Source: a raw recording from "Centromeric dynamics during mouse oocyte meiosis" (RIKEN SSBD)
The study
Confocal time-lapses of mouse oocytes in meiosis, concerning SUMO, PIAS ligases, Sgo2 and PP2A at centromeres, and centromeric cohesion.

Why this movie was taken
One oocyte, genotype Sgo2+/+, expressing mNeonGreen-CENP-C. Other recordings in the set use Sgo2-/- oocytes, or a dominant-negative SUMO ligase (PIAS1 C350S) fused to CENP-C, so this one is probably a comparison case (inferred). Left panel: fluorescence, a maximum projection of 21 planes 1.2 µm apart, so depth is lost; green is the CENP-C fusion, which targets kinetochores, magenta is H2B-mCherry (chromosomes). Right panel: transmitted light, middle plane only. 0.068 µm per pixel, field 30 µm. 243 frames about 1.81 min apart, 0 to 437.5 min; 21 frames are missing and black. It is one of two recordings in the session, probably consecutive parts. The meiotic stage at the first frame is not recorded. Jumps of the whole field are probably microscope re-centring. Images are smoothed, gamma 0.8, fixed contrast per channel; bleaching is uncorrected. No treatment is stated. The recording was not chosen for its content and may be uneventful.

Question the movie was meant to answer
How do the chromosomes and their kinetochore signals behave over time in this oocyte?

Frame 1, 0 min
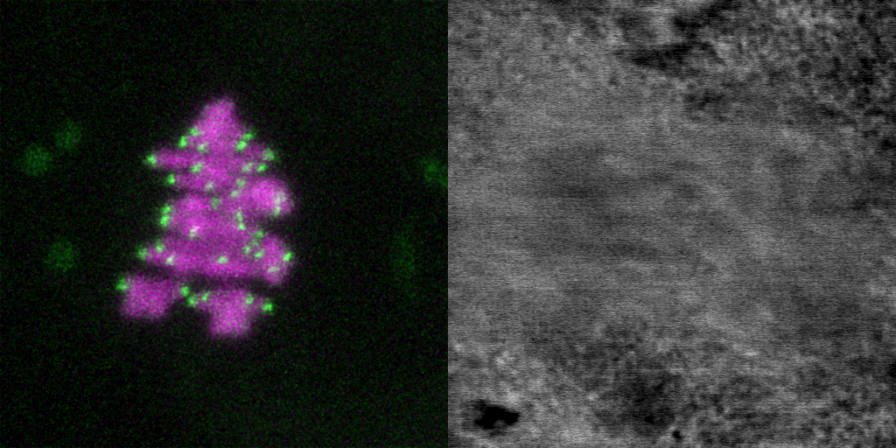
This mouse oocyte is most likely in late prometaphase or metaphase of meiosis I, with its bivalents aligned and under tension. H2B-mCherry shows thick, lobed chromosomes gathered in a band. Most CENP-C spots lie along the band's two opposite faces, as expected when homologous kinetochores are pulled toward opposite poles. Several bivalents are stretched between their kinetochores, and arms bulge outward at the ends of the band. Some CENP-C signals look paired, perhaps sister kinetochores lying side by side, although projection can also overlay neighbours. The granule-poor zone in transmitted light fits a spindle that excludes organelles, its long axis crossing the plate. The faint round CENP-C patches away from the chromosomes are unexplained; they may be material near the poles or cytoplasmic aggregates.

Mouse oocytes normally form 20 bivalents, held together by crossovers and arm cohesion. At anaphase I, separase cleaves arm cohesin and homologues part, while Sgo2 with PP2A protects centromeric cohesin so that sisters stay joined until meiosis II. The wider study asks how SUMO ligases influence that protection. This Sgo2+/+ cell, probably a comparison case, can show whether kinetochores stay oriented and, if anaphase comes, whether the chromosomes segregate in an orderly way.

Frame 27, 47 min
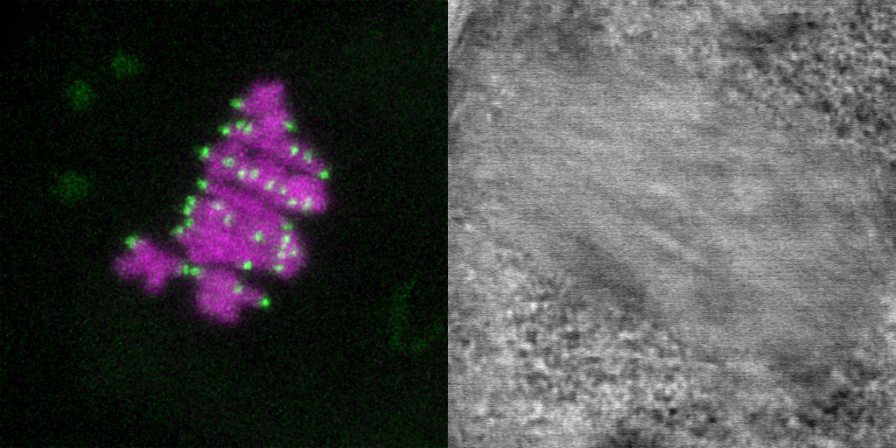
The oocyte remains in metaphase I or late prometaphase: no homologues separate, and the bivalents stay stretched between kinetochores while the whole spindle slowly turns. The chromosome axes and the fibrous texture in transmitted light tilt together by roughly 15 to 20 degrees. The faint CENP-C patches swing the same way, rising on one side of the plate and sinking on the other, so they probably lie at or near the spindle poles rather than drifting freely, though their identity is still open. Rotation or rolling probably also reshuffles which kinetochores overlap in projection.

My earlier "aligned" was too broad: one bivalent at the plate's edge sits displaced toward one pole throughout. Its CENP-C spots, one on the poleward side and one toward its neighbour, stay about 4 µm apart along the spindle axis, suggesting bi-orientation with uneven forces or incomplete congression. Other bivalents pack somewhat closer together. Arm cohesion evidently still holds, consistent with separase remaining inactive, although its activity is not reported here.

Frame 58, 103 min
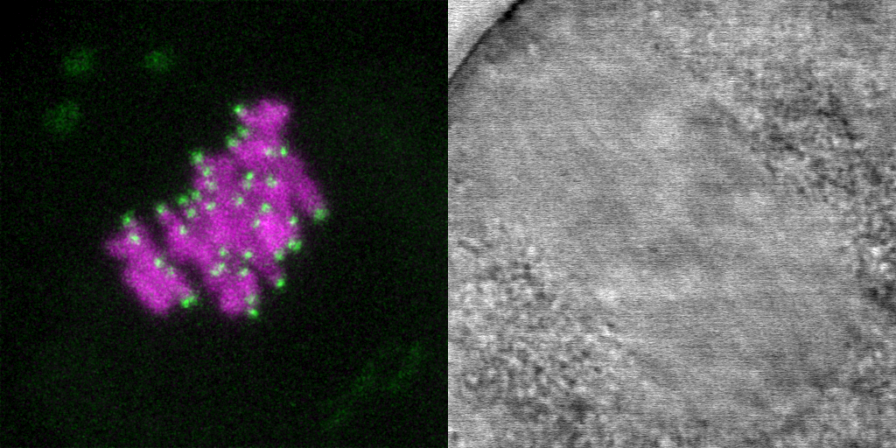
The oocyte is still holding its homologues together in meiosis I while the spindle keeps turning. CENP-C spots still crowd both faces of the band, and no two sets of chromosomes part. More spots now overlie the chromatin, most simply because bivalents shift or the plate rolls under projection.

The displaced bivalent keeps lagging until about 76 min; by 94 min its chromatin overlaps its neighbour's. Its leading kinetochore remains poleward at 103 min, though less so, suggesting partial congression as microtubule forces balance, although overlap in depth could mimic this.

The CENP-C patches on both sides swing another 10–20 degrees with the spindle. On one side they have drawn into a streak roughly parallel to the plate, which strengthens the pole interpretation and fits a broad, acentriolar pole. The opposite patches now lie only 3–5 µm from the visible oocyte edge, so that pole may be nearing the cortex, as in spindle migration before polar-body extrusion; the plate itself has moved too little to confirm it.

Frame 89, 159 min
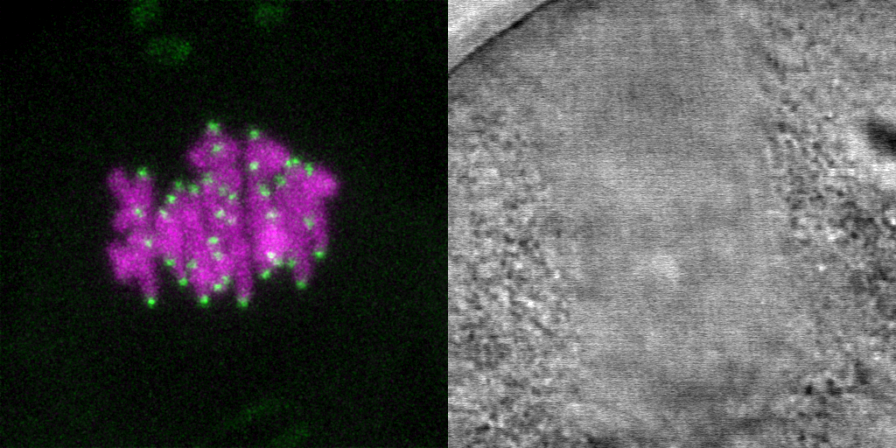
The oocyte keeps its homologues joined in meiosis I for another 56 minutes. Its bivalents remain under opposing pull, now resolving into parallel rods along the spindle axis, several tipped by CENP-C at the plate face. One slender bivalent at the plate's edge reaches unusually far at 150 min, then appears shorter, perhaps from fluctuating tension or a tilt in depth.

The spindle turns steadily by another 30–40 degrees: chromosome rods, CENP-C patches and the organelle-poor zone rotate together, reinforcing the polar reading of the patches. The visible oocyte edge also swings about 15 degrees the same way, so whole-cell rolling may contribute. One pole stays near the cortex without a clear net approach, so I still cannot show spindle migration.

Congression is less settled than I suggested: at 112–141 min the displaced chromatin again juts poleward, with a gap behind it at 141. That gap closes by 159, but some bivalents still sit poleward of the plate.

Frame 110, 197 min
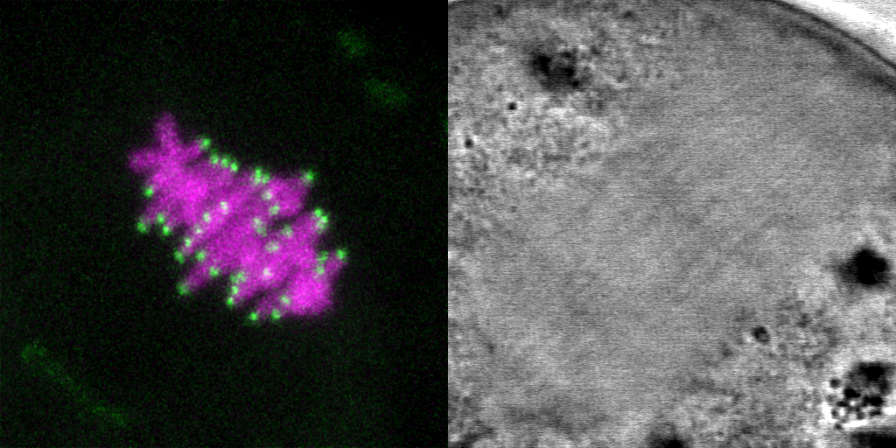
The oocyte still holds its homologues together in metaphase I or late prometaphase, while the plate grows more orderly. Between 172 and 197 min, CENP-C spots fall into more even rows along the two faces, with rod-like bivalents stretched between them. Near the cortex-facing side, two bivalents that jutted poleward until at least 177 min merge into the plate or nearly so, although one tip still leads. This fits better-balanced microtubule pull, with turning in depth as an alternative.

The spindle turns faster than before, its bivalents swinging by about another 55 degrees, mostly after 172 min. Its axis now points almost straight at the nearest visible cortex, which at 159 min lay well to one side. That orientation would suit polar-body extrusion, but the plate remains about 16 µm from this edge, so migration is still not shown. The CENP-C patches follow in the same direction, and those at the inner pole form an 8 µm streak parallel to the plate, consistent with a broad acentriolar pole.

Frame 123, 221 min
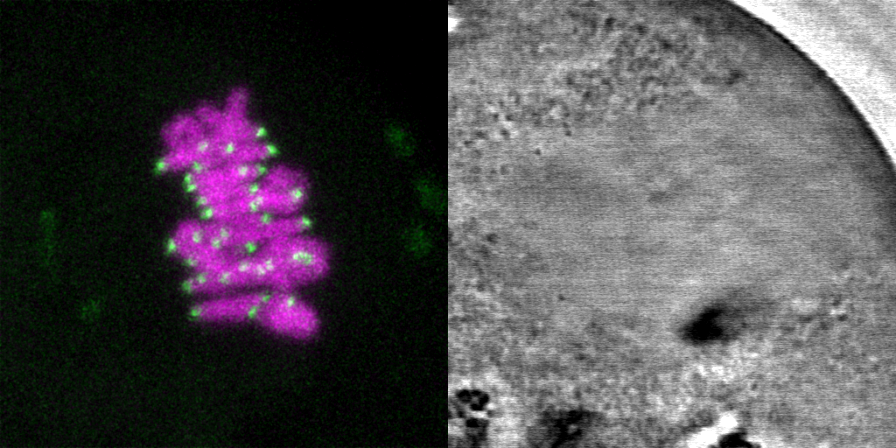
The oocyte still holds its homologues together in meiosis I while the spindle keeps turning, by a steady 30–35 degrees. Bivalents remain stretched as parallel rods, now nearly in line with both polar CENP-C patches, and no two chromosome sets part.

The spindle probably also tilts in depth. Cortex-side chromosomes change from pointed rods at 204–210 min to rounded lobes with CENP-C inside them by 217–221. The span between the polar patches falls from about 29 to 24 µm, with both halves shortening. True spindle shortening or rearranged bivalents are alternatives. My earlier "more orderly" plate may therefore partly reflect viewing angle, because its even kinetochore rows are now less distinct.

The plate now lies about 13 µm from the nearest visible edge, down from 16, and the outer patches lie within roughly 1–2 µm. This is the first hint of approach to the cortex, but the oocyte outline also changes, so rolling or a focus shift could mimic it. The axis still faces cortex, though less squarely than at 197 min.

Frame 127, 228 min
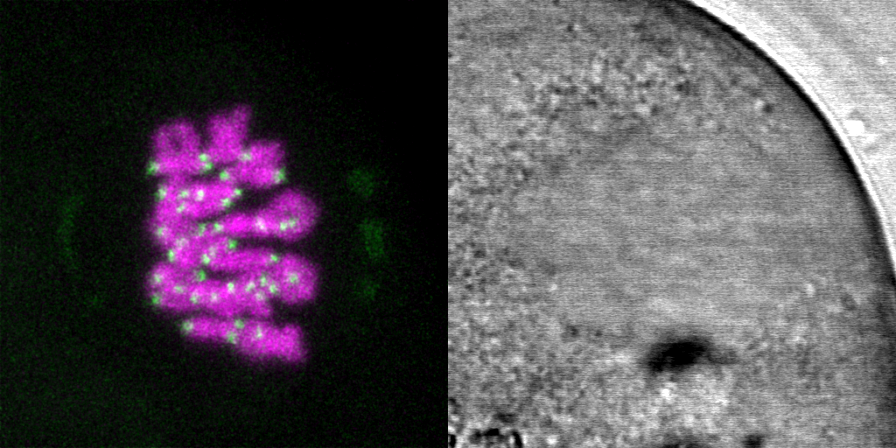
The oocyte still holds its homologues together in meiosis I, while the spindle turns a further 10–15 degrees and probably tilts more steeply in depth. The polar CENP-C patches keep rotating with the bivalents, but their span shortens from about 24 to 20 µm. More CENP-C spots lie within the chromatin outline and fewer mark the cortex-facing side, as expected for an oblique view. Real spindle shortening remains possible. The clefts that open now run between neighbouring bivalents, parallel to the spindle axis, so they are not homologues parting at anaphase.

At the plate's edge, one bivalent forms an open loop pointing away from the spindle, with CENP-C at either side of its base. This probably shows poleward-pulled kinetochores with arms still joined by a crossover and cohesin, although overlap could produce a similar outline.

The approach to the cortex I suggested at 221 min now looks weaker: the plate stays about 13 µm from the visible edge, and the outer patches sit about 3–4 µm from it.

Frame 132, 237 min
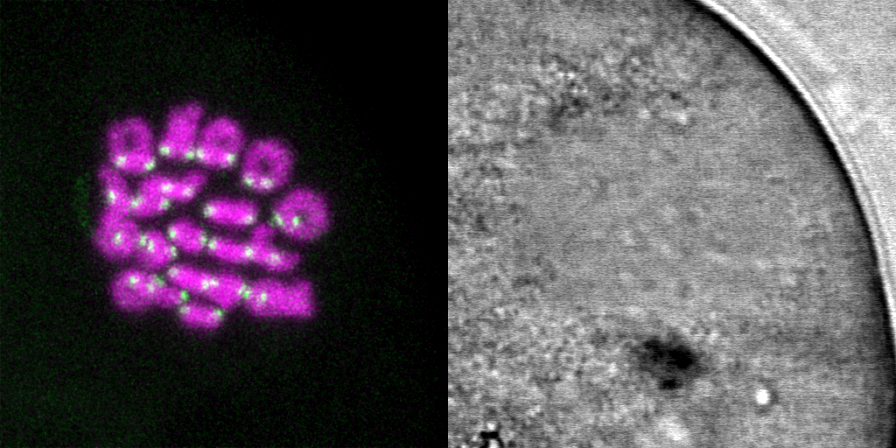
The whole spindle is tipping further toward an end-on view, so the bivalents that overlapped before now spread out across the metaphase plate; the oocyte has not entered anaphase. The polar CENP-C patches draw in from about 20 to 17 µm apart by 235 min, then the cortex-side one is no longer distinguishable. Meanwhile, the chromosome mass becomes nearly round, about 15–16 µm across. One edge bivalent's CENP-C spots go from about 3.3 to 2 µm apart, probably through foreshortening, although reduced tension could contribute. Together these changes favour tilt over the spindle shortening I kept open earlier.

Roughly 18–20 chromatin bodies can be told apart, many with two CENP-C spots, compatible with 20 intact bivalents. Several outer ones are closed rings with both kinetochores on the side facing the plate's interior and arms outward. This supports my loop reading at 228 min. Such rings probably reflect two crossovers, one near the centromeres and one distal, locked by arm cohesin.

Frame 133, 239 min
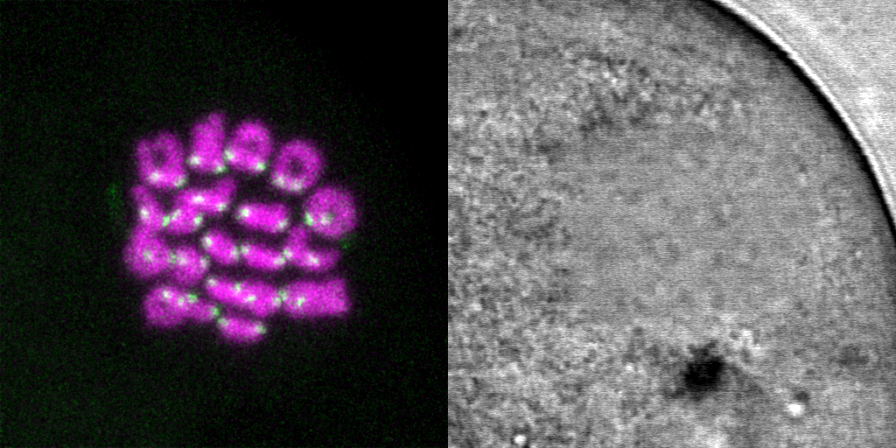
The oocyte still holds its homologues together in meiosis I, and the spindle turns about 6 degrees more in under two minutes, with the chromosome array rotating almost as a unit. Kinetochore spacing in clearly separate bivalents stays near 2–2.8 µm, so no new loss of tension or parting is evident, and ring bivalents remain closed by their arms. The plate, cortex and cytoplasmic granules shift together by about 2 µm, so this is not spindle migration.

Small changes in overlap help separate neighbours: in two rows, what looked like one CENP-C signal where adjacent bivalents meet now resolves into two. This supports separate bivalents, each with its own kinetochore pair.

The cortex-side polar patch I called indistinguishable at 237 min is faintly visible beside the outermost ring, about 16 µm from its partner, fitting a still oblique rather than fully end-on spindle.

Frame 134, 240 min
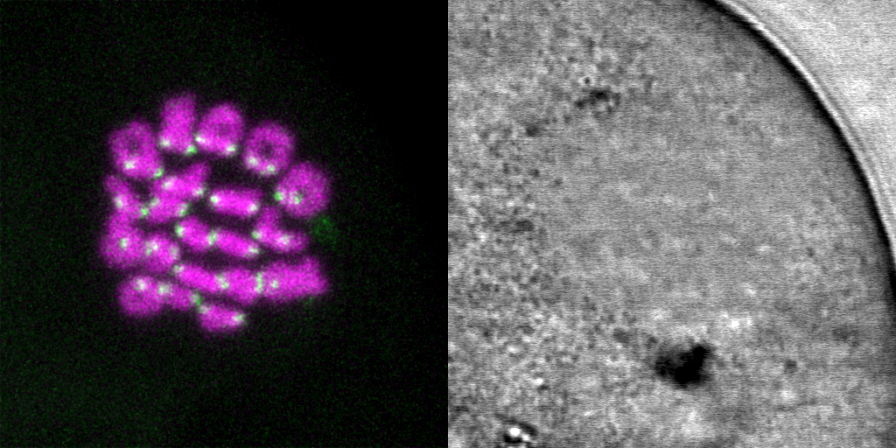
The oocyte still holds all its homologues together in meiosis I. The spindle turns only about 3–5 degrees, with the chromosome array moving nearly as a unit. CENP-C spacing in well-separated bivalents barely changes (about 2.6 µm in the central rod, 2.4 µm in the outermost small one), so tension looks steady. The rings stay closed, implying that arm cohesion still links the homologues.

Where bivalents lie end to end, the neighbouring kinetochores that had just resolved draw together again in two rows, while each bivalent keeps its own spacing. This reversal is most simply a small change in spindle tilt, not new attachment or pairing between neighbours.

The cortex-side polar patch is clearer beside the outer ring, but its inner partner is no longer distinguishable, so I cannot measure the pole span. The chromosomes shift about 2 µm, roughly away from the visible cortex, and a large cytoplasmic inclusion shifts partly with them; this gives no support for cortical approach.

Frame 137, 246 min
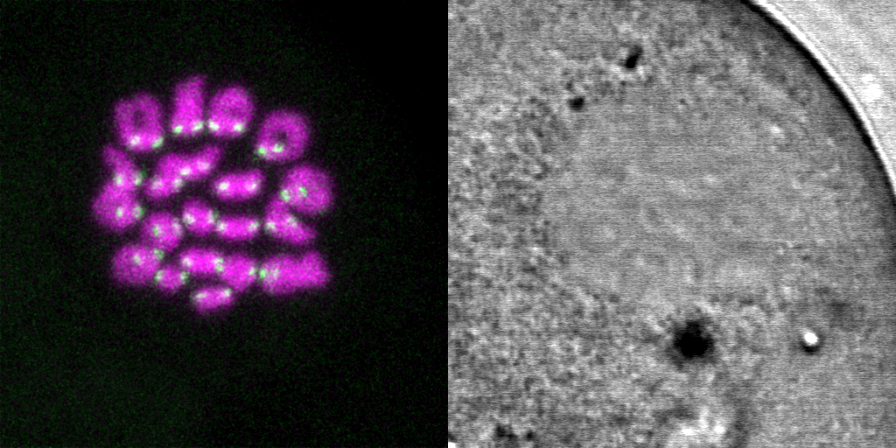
The spindle tips further toward end-on, so the oocyte now shows its metaphase plate as a flat array of well-separated bivalents, with no homologues parting. CENP-C spacing falls from about 2.6 to 1.7–2 µm in the central rod and the outermost small bivalent, and less strongly in some rings. The cortex-side polar patch is lost after 242 min, as if it were now projected over the chromosomes. A shared loss of tension could also bring kinetochores together, but not explain these changes jointly. The kinetochore axes swing about 15–20 degrees while the array as a whole does not rotate with them, which also points to tilt in depth.

Gaps now open between end-to-end neighbours, and I can count about 20 bodies, most with two CENP-C spots. This strengthens the case for the full mouse set of 20 intact bivalents, with arm cohesion still holding the rings. The organelle-poor zone becomes rounder, fitting a spindle seen more nearly in cross-section.

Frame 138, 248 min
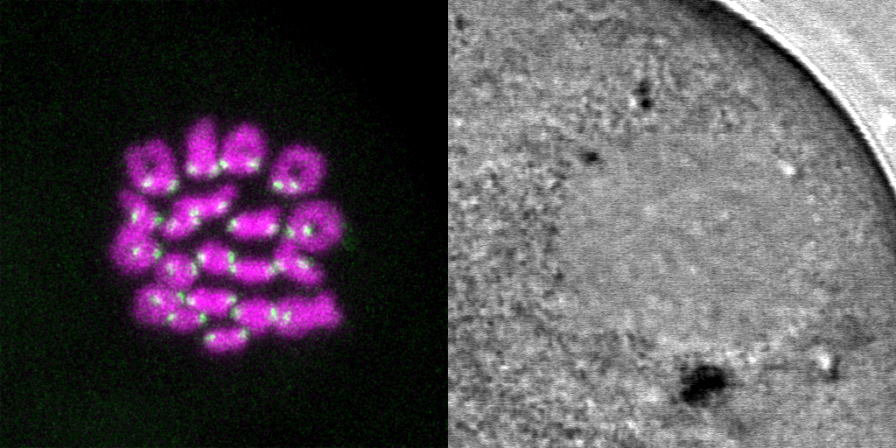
The oocyte still holds its homologues together in meiosis I, and the spindle probably rocks partway back from its near end-on view. CENP-C spacing widens from about 2.0 to 2.7 µm in the central rod and from about 1.9 to 2.2 µm in the outermost small bivalent. Neighbouring kinetochores in several end-to-end rows close up again. Two ring bivalents on the cortex-facing side keep a spacing of only about 1.0–1.2 µm, perhaps because their axes lie at a different angle in depth. Fluctuating tension could contribute to this uneven change, but the widening only restores the spacing seen at 240 min, so it is not the start of anaphase.

My 246 min tilt was therefore partly reversible rocking, not steady progress toward end-on. The rings stay closed and the array keeps its arrangement, implying that arm cohesion holds. Chromosomes and cytoplasmic inclusions shift together by about 3 µm, so this is not spindle migration.

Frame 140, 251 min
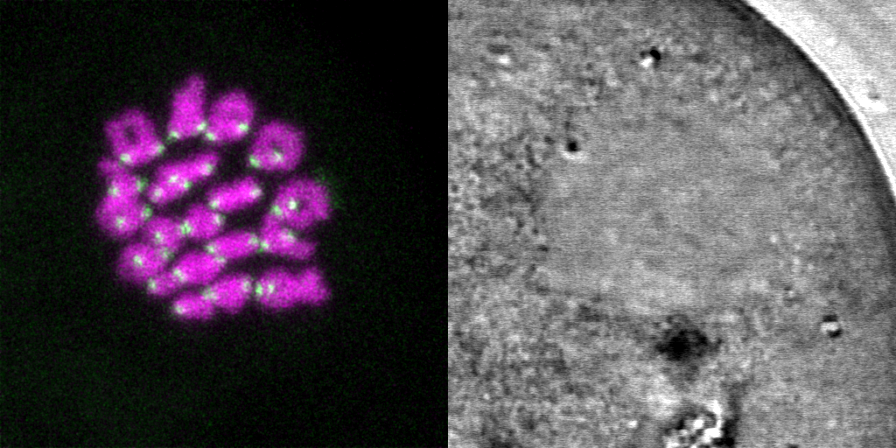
The spindle keeps rocking away from end-on, and the oocyte still holds its homologues together in meiosis I. In under four minutes the kinetochore axes swing about 20 degrees in the central rod and less in the outer rings, all in the same sense, while the chromosome array barely turns. CENP-C spacing widens from about 2.7 to 3.0 µm in the central rod and from about 1.6 to 2.5 µm in one ring. A faint polar CENP-C patch shifts around the outer ring in the matching direction, which favours tilt over independent bivalent movement, although tension could add to the widening.

A gap opens beside the large outer bivalent, showing that both adjacent CENP-C spots are probably its own. They stay only about 0.8 µm apart, perhaps because its axis lies mostly in depth. The rings remain closed, so this is not anaphase. Chromosomes and the large inclusion shift together by 2–3 µm, slightly away from the visible cortex, suggesting cell rolling or bulk displacement rather than spindle migration.

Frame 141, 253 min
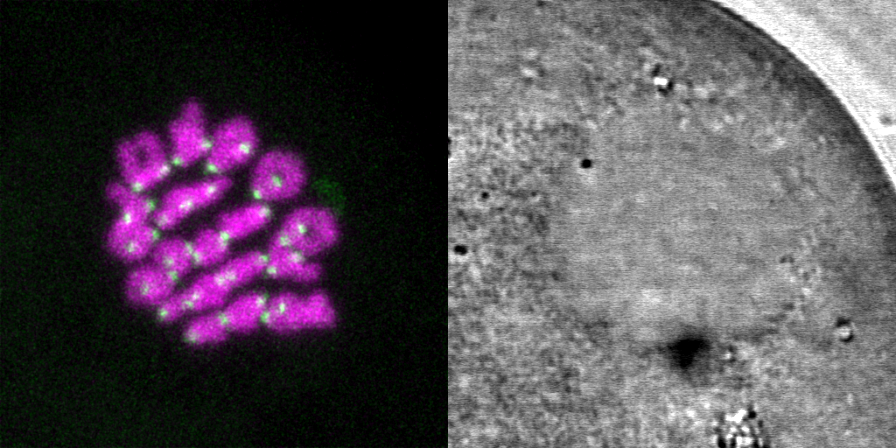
The spindle probably keeps changing the direction of its tilt, and the oocyte still holds its homologues together in meiosis I. In two minutes the kinetochore axes of most clear bivalents swing together by about 15–18 degrees, while the array they form barely turns. The polar CENP-C patch beside the outer rings becomes clearer and shifts around the array in the same sense, which again supports a shared tilt.

CENP-C spacing changes unevenly: about 2.9 to 3.2 µm in the central rod and 0.8 to 1.25 µm in the large outer bivalent, but slightly less or unchanged in two rings. The widening outer pair supports my view that its axis lay mostly in depth. "Away from end-on" at 251 min was too simple; the spindle axis seems to wobble, although local tension may add to these differences.

End-to-end bivalents overlap into longer rows, but each keeps its own kinetochore pair and the rings stay closed, so arm cohesion evidently holds. The plate stays about 14 µm from the visible cortex.

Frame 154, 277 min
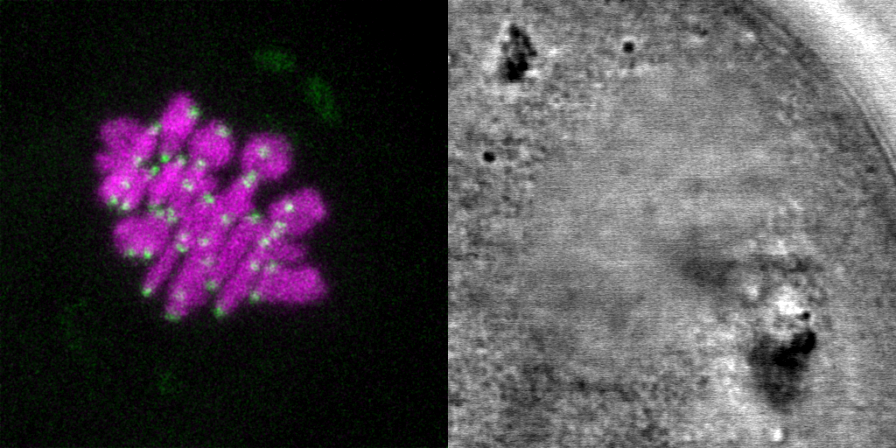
The spindle tips steadily back toward a side view, and the oocyte still holds its homologues together in meiosis I. The polar CENP-C patches move clear of the chromosomes. One side shows two patches from 257 min, and faint opposite ones appear by 269, giving a span of about 22 µm, up from 16–17 near end-on. At each pole they line up roughly parallel to the plate, fitting broad acentriolar poles.

The bivalents lengthen into parallel rods, with their axes swinging about 25 degrees. CENP-C spacing in one slender edge bivalent grows gradually from about 2.2 to 3.7 µm, and in the large outer one from 1.3 to 2.2 µm, mostly after 264 min. Tilt best explains these joint changes; rising tension before anaphase could add to them, but no chromosome sets part.

At 253 min I doubted the turn away from end-on, but it proves sustained. Large cytoplasmic inclusions shift and change focus too, so whole-cell rolling probably contributes. The plate stays about 13 µm from the visible cortex.

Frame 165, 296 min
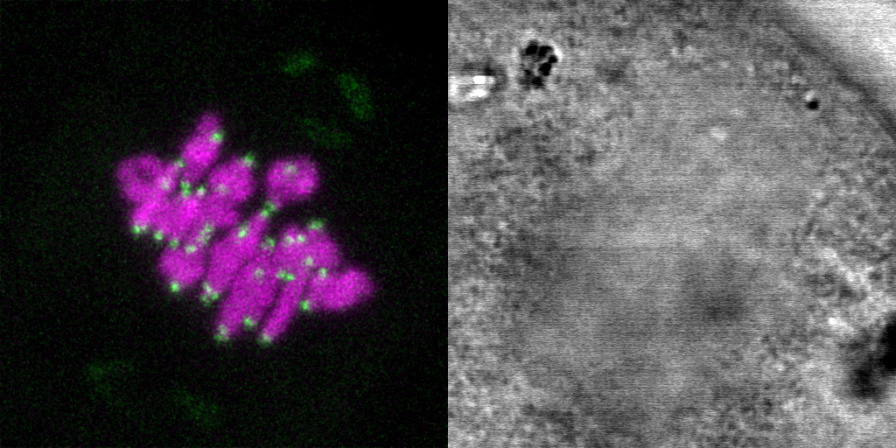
The spindle has largely stopped tipping and settles in side view, while the oocyte still holds its homologues together in meiosis I. The polar CENP-C patches stay about 22–23 µm apart, and their axis turns only a few degrees. Kinetochore spacing holds near 2.2–2.4 µm in the large outer bivalent and fluctuates around 4 µm in the one reaching furthest toward the cortex. With the view nearly constant, this steadiness argues against a sustained rise in tension before anaphase, which I had left open. The clefts widening by 296 min run between neighbouring bivalents, along the spindle axis, so they are not homologues parting.

A third patch emerges on the cortex-facing side from 280 min, suggesting that this pole has several foci, as expected without centrioles. The plate comes no closer to the cortex. The large inclusion moves about 5 µm outward relative to the plate while another barely shifts, so local cytoplasmic movement probably adds to the whole-cell rolling I proposed.

